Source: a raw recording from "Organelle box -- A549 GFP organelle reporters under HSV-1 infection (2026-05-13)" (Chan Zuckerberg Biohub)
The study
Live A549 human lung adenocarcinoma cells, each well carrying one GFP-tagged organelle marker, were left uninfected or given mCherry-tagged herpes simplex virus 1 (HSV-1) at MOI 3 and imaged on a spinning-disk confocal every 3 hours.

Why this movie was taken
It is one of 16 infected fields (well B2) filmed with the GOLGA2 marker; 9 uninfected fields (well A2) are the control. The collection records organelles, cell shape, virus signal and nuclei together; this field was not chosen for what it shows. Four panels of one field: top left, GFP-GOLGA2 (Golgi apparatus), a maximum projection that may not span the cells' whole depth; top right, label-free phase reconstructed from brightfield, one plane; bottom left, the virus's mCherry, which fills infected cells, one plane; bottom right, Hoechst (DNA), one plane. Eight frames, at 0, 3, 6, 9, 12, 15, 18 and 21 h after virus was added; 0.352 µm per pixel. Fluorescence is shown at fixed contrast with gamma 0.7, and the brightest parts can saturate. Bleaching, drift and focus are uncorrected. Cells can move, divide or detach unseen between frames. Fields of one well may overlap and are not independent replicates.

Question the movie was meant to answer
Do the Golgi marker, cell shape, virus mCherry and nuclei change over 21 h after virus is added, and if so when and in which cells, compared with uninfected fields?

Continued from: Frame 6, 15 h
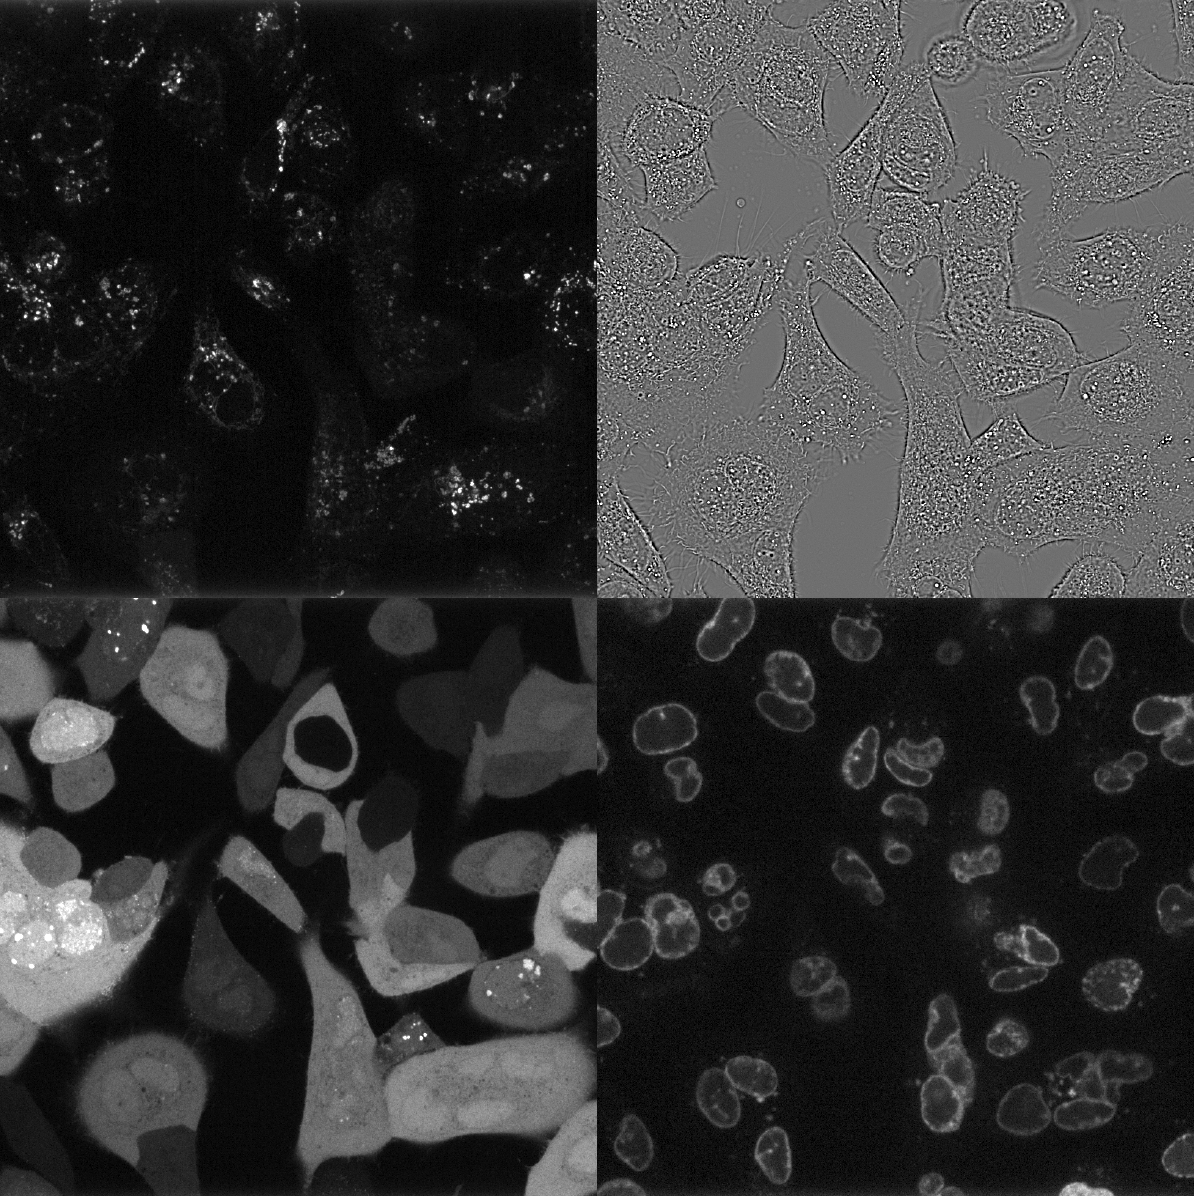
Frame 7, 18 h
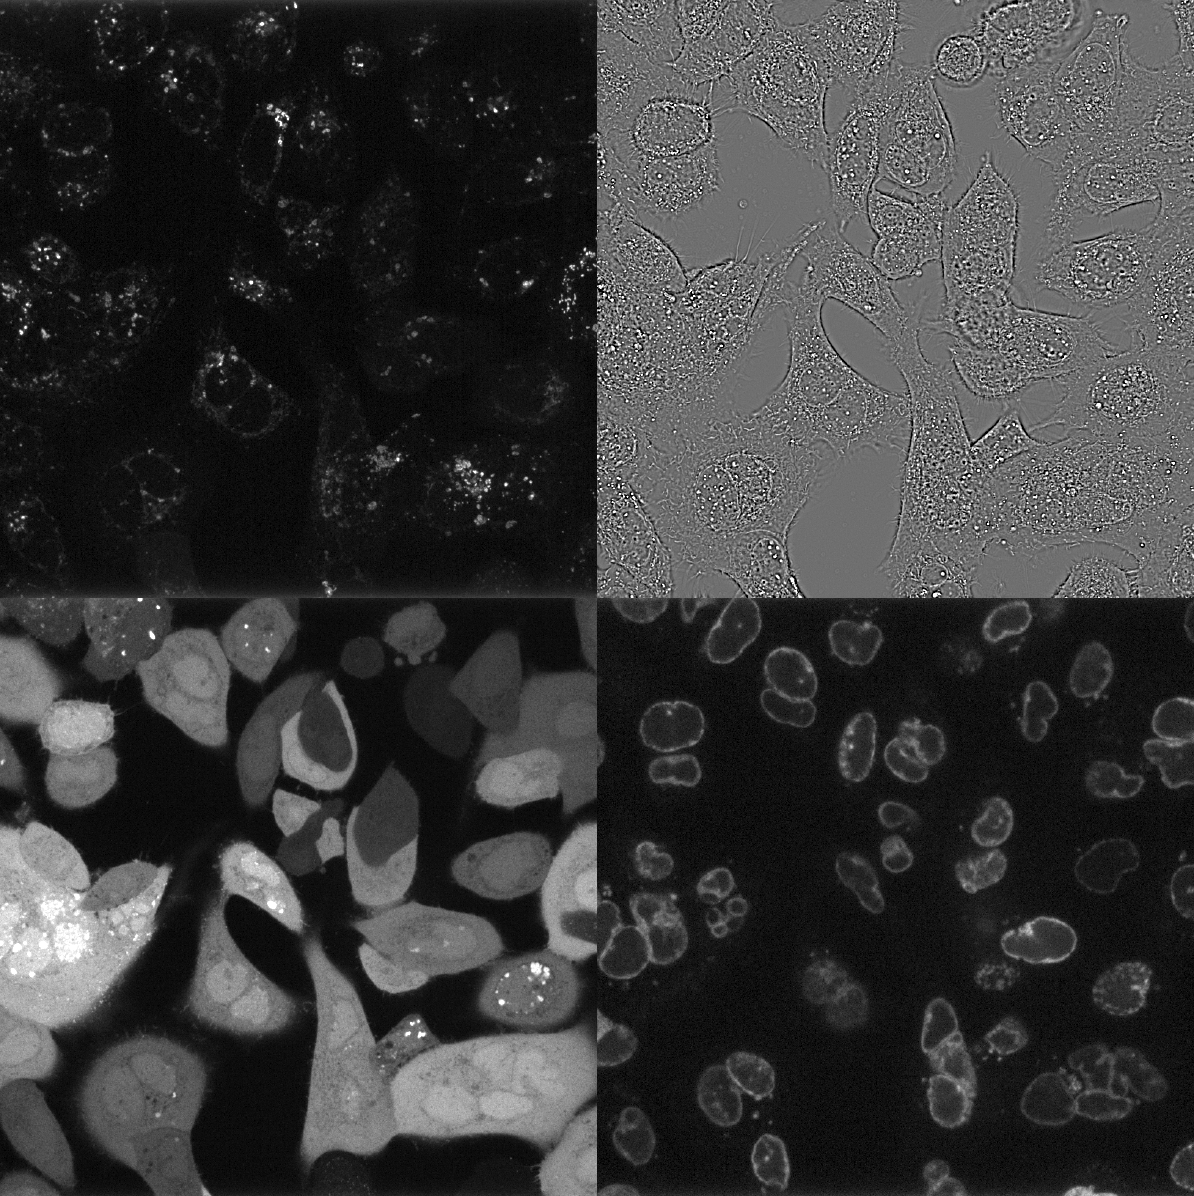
Late-expressing cells are catching up, the syncytium has probably gained another cell, and some heavily infected cells are losing attachment. The micronucleated cell that indented the syncytium was dark at 12 h and intermediate but bounded at 15 h. Its mCherry step has now vanished and its micronuclei lie in cytoplasm as bright as the syncytium's, while the dimmer cell beside it keeps a sharp edge. Membrane fusion and mixing in this one contact explain that best.

The broad binucleate cell in the gap is much brighter, with mCherry enriched in both nuclei and GOLGA2 puncta outlining them. In a short cell beside it, fine nuclear puncta have given way to bright larger foci, and a cell at the upper edge has gained foci.

The dark cell inside the mCherry crescent is now weakly positive, yet a sharp intensity step remains. It probably switched on its own viral expression rather than receiving cytoplasm. It has elongated and opened the ring, so deep indentation or overlap now seems likelier than complete enclosure.

The upper-left cell has contracted further, leaving fine retraction fibres, but its nucleus remains intact. A rounded mCherry-positive cell near the top is blebbing, consistent with cytopathic injury, though death is unproven. Golgi dispersal largely persists; in the former spindle-shaped cell, now broader, GOLGA2 gathers at one pole, so dispersal is not uniform.

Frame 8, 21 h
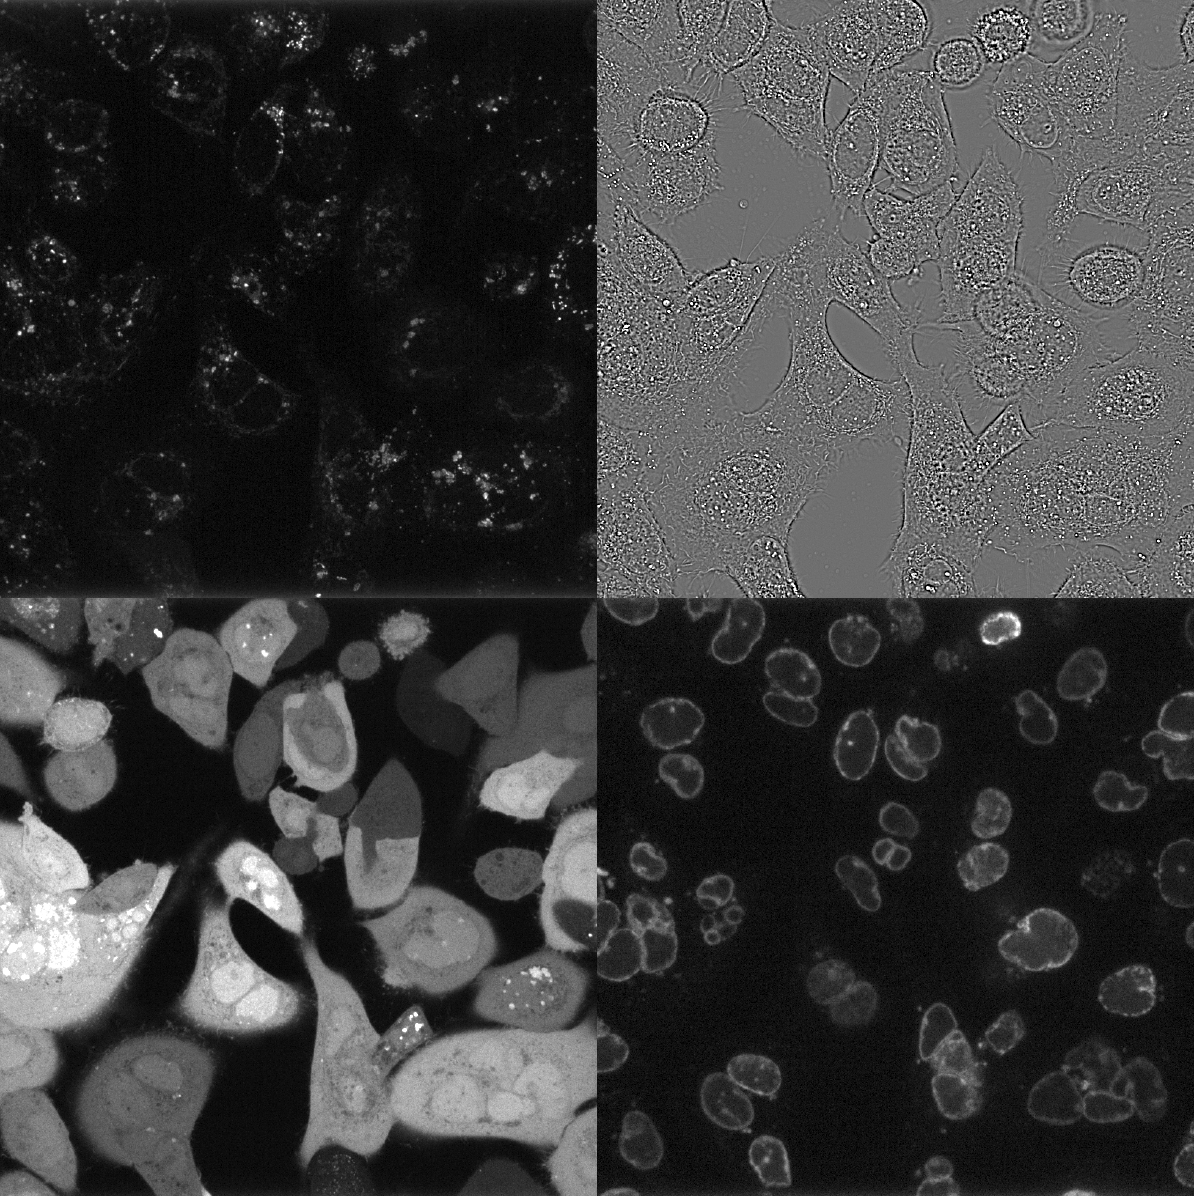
The infection is ending in injury, with one cell now probably dead. The blebbing cell near the top has shrunk into a mCherry-positive knot, and its nucleus, a thin DNA rim at 18 h, has collapsed into intensely Hoechst-bright chromatin; this pyknosis supports death, though not a specific pathway. At the right, another infected cell has rounded onto retraction fibres as its nucleus faded, partly perhaps by lifting out of focus.

Below the two-toned pair, the sharp mCherry step between an oval cell and its crescent-shaped neighbour has vanished. Fusion and cytoplasmic mixing are likely, but the neighbour's clumped nucleus is no longer distinct, so its death or displacement remains possible. The pair itself stays unfused, the dimmer cell indenting the brighter one.

Viral mCherry keeps accumulating in the broad binucleate cell's nuclei, and nuclear foci in the short cell above it have become larger patches. The formerly dark enclosed cell has brightened further. GOLGA2 remains mostly scattered, without general Golgi recovery: in a typical cell here its largest piece holds about 60% of the signal. In uninfected cells at the same hour it holds over 90%, so the dispersal accompanies infection and is not an effect of long imaging alone.

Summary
HSV-1 expresses and replicates its genome in the nucleus and, as other work shows, envelops its particles at Golgi-derived or endocytic membranes (PMC6681629, PMC8262985). Infection therefore strains both compartments.

At 0-3 h these A549 cells mostly kept compact juxtanuclear Golgi, and a dividing cell returned to interphase. At 6 h a few cells expressed mCherry, some nuclei had hollow interiors with DNA rims, Golgi had scattered in the binucleate cell and swollen in an edge cell, and cells had retracted. By 9 h nearly half the cells were mCherry-positive, and one probable syncytium contained at least four nuclei. By 12 h hollow nuclei and fragmented GOLGA2 were widespread, and a second fusion was likely.

From 15 h granules filled the upper-left cell's nucleus and some syncytial nuclei, while late cells began expressing. By 18 h a micronucleated neighbour had probably joined the syncytium. At 18-21 h others rounded, and one probably died with a pyknotic nucleus. Most cells remained attached, with scattered Golgi.

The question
Yes, all four features changed, and three uninfected fields did not show these changes. mCherry was first visible at 6 h, clear in about 45% of nuclei at 9 h, 73% at 12 h and all by 18 h; controls stayed at background. DNA-rimmed nuclei rose from 11% at 6 h to 29, 68 and about 85% at 9, 12 and 21 h, against 0-7% in controls. The share of a cell's GOLGA2 in its largest piece (median) fell from 0.97 at 6 h to 0.75 at 12 h and about 0.6 from 15 h, against 0.9 or more throughout in controls. In the upper-left cell the nucleus changed before the Golgi dispersed. Retraction opened the sheet between 3 and 9 h, whereas control cells spread and closed their gaps. Rounding of infected cells and death came at 15-21 h. A second infected field followed the same course. GOLGA2's brightest signal fell by about half here and a quarter in two controls, so bleaching explains only part; Hoechst dimmed in controls too, so rims, not brightness, report infection. Microtubule loss, known in HSV-1-infected cells (PMC2882321), could scatter the Golgi but was not imaged. There is one well per condition, and 3 h steps limit ordering.

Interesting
1. Fusion is selective. Infected neighbours keep sharp mCherry steps through 21 h, yet one micronucleated cell, dark at 12 h and intermediate at 15 h, lost its boundary with the syncytium by 18 h while the cell beside it stayed separate. Fusion may depend on glycoprotein levels or contact. Fairly confident for the large syncytium and this late partner, less for the others. Test with membrane labels, faster z-stacks and gB or gH blockade.

2. Nuclear mCherry patterns are set nucleus by nucleus. Within one syncytium two nuclei kept large peripheral foci from 9 to 21 h while others filled with granules, and a small dim cell had foci at 12 h that brighter cells lacked. Foci may be replication or capsid-assembly sites, or reporter aggregates. The pattern is clear, its identity unknown. Test by identifying the tag, then staining ICP8 and VP5 with EdU labelling.

3. Some cells start late and spread again. The mCherry-dark cells narrowed in the gap at 12 h, one with its Golgi already scattered, gave way at 15 h to a broad, weakly positive binucleate cell, bright by 18 h. This could be delayed expression or secondary infection, with fusion or recovered adhesion. Moderate confidence in late onset, low in mechanism. Test with neutralizing antibody after entry, which blocks extracellular reinfection but may not block cell-to-cell spread, plus minute-scale tracking.

